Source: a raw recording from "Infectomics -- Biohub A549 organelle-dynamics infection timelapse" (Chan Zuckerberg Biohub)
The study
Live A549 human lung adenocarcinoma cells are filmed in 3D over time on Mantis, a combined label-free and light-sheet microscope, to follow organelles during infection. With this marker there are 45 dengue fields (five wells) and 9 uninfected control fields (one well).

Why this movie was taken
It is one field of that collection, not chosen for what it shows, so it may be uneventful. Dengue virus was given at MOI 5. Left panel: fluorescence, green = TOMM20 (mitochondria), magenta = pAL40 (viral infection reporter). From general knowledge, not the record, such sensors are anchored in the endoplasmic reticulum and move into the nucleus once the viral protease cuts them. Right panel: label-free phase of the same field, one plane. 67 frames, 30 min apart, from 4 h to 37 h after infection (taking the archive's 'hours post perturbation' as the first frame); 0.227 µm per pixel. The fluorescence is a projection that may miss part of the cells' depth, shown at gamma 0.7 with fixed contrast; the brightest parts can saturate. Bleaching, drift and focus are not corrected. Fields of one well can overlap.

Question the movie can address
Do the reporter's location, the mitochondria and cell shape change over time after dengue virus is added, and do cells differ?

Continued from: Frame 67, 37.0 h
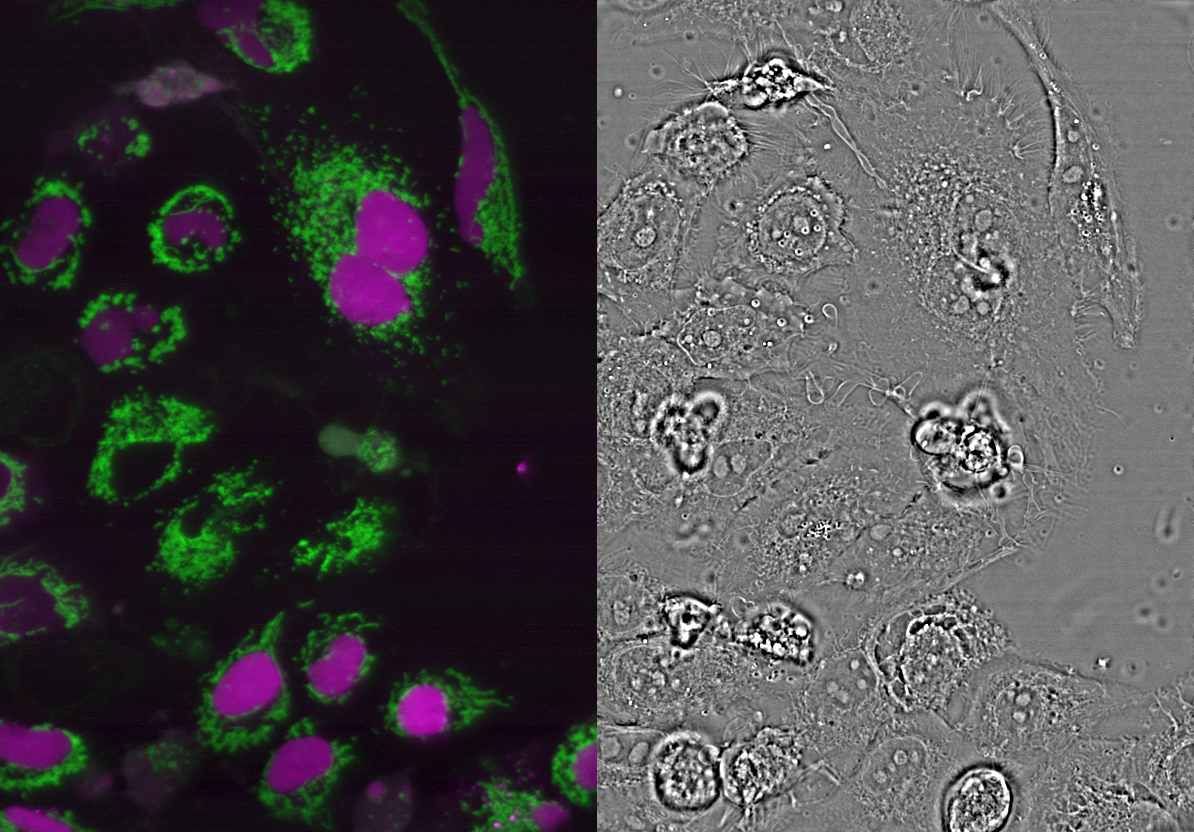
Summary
Dengue RNA is translated at the ER, where the viral protease works. If pAL40 behaves like similar sensors, cleavage frees it to enter the nucleus. At 4 h reporter was mainly cytoplasmic. Nuclear signal began rising in some cells by about 8.5 h, the onset reported for a sensor of this design [PMC9640912]. Several nuclei had filled by 10 h, and the slower binucleate cell by about 15 h; its nuclei were strong at 17.5 h. The left-edge lineage stayed dim, and reporter-poor cells could not report infection.

Probable protease activity did not stop division: reporter spread through mitotic cells and refilled daughter nuclei, often within an hour, presumably by re-import of already cleaved protein. TOMM20 networks persisted in most interphase cells, shifting between threads, rods and dots. Vacuoles and round surface bodies developed, then regressed in several cells, though one cell was still vacuolated at 37 h.

Collapses began at 13.5 h with an early responder, and recurred at 18.5 h, around 24.5–26 h in a reporter-poor cell, at 30 h in the central cell, at 32.5 h in the small upper cell, and in at least four more cells from 34 h. The binucleate cell survived.

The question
The movie answers this partly. Reporter location clearly changes: it is cytoplasmic at 4.0 h, nuclear in several cells at 10.0 h, and strongly nuclear in most expressing cells by 17.5 h. The median nuclear-to-cytoplasmic ratio rises from about 0.6 at 4 h to about 5 at 18 h. A dengue field from another well does the same, while three fields of the uninfected well stay near 0.5 to 0.65 up to 36 h, so leakage, ageing and imaging do not explain it. Mitochondria rearrange throughout, but there is no uniform fragmentation; the central cell's threads lengthened before it collapsed at 30 h. General TOMM20 dimming also occurs in the uninfected fields, so it is probably bleaching. Shape changes through migration, mitosis (17.5 h), surface bodies (27.0 h) and death (37.0 h). Cells clearly differ in response time, signal, division and survival.

The link from infection to death or vacuolation is weaker. The uninfected fields sampled showed few corpses, but they come from one well and are more crowded, and some of their cells carry sparser surface bodies. An independent marker is needed to confirm infection cell by cell.

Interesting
Cleaved reporter appears to be inherited. Daughters refill faster than the original signal arose, so counting bright nuclei could overestimate new infections. Daughters in uninfected fields re-form dim nuclei, so division alone does not fill them. I am fairly confident of the refilling, less so of its source. Lineage tracking with viral RNA or NS3 staining, plus a protease inhibitor added before mitosis, would test it.

The binucleate cell responded late yet outlived the early-responding central cell, with mitochondria largely reduced to dots and short rods by 27 h. Its size may dilute viral products, or it may tolerate damage; this is speculative from one cell. In other A549 work dengue protease cuts mitofusins and impairs fusion [PMC4696832], so comparing many cells for size, ploidy, reporter onset, mitochondrial length and survival would help. A corpse remnant shrank over its nuclei, perhaps after engulfment; membrane and lysosome markers could show that.

Vacuoles and surface bodies often reversed. One upper-left cell vacuolated from 29.5 h, its nuclear reporter dimmed, and both changes had largely reversed by 35 h. Surface bodies appeared in two lineages within an hour of division. The cause is not clear: ER swelling, endosomes or blebbing could contribute. ER, endosome and membrane markers, with matched controls, would distinguish them.

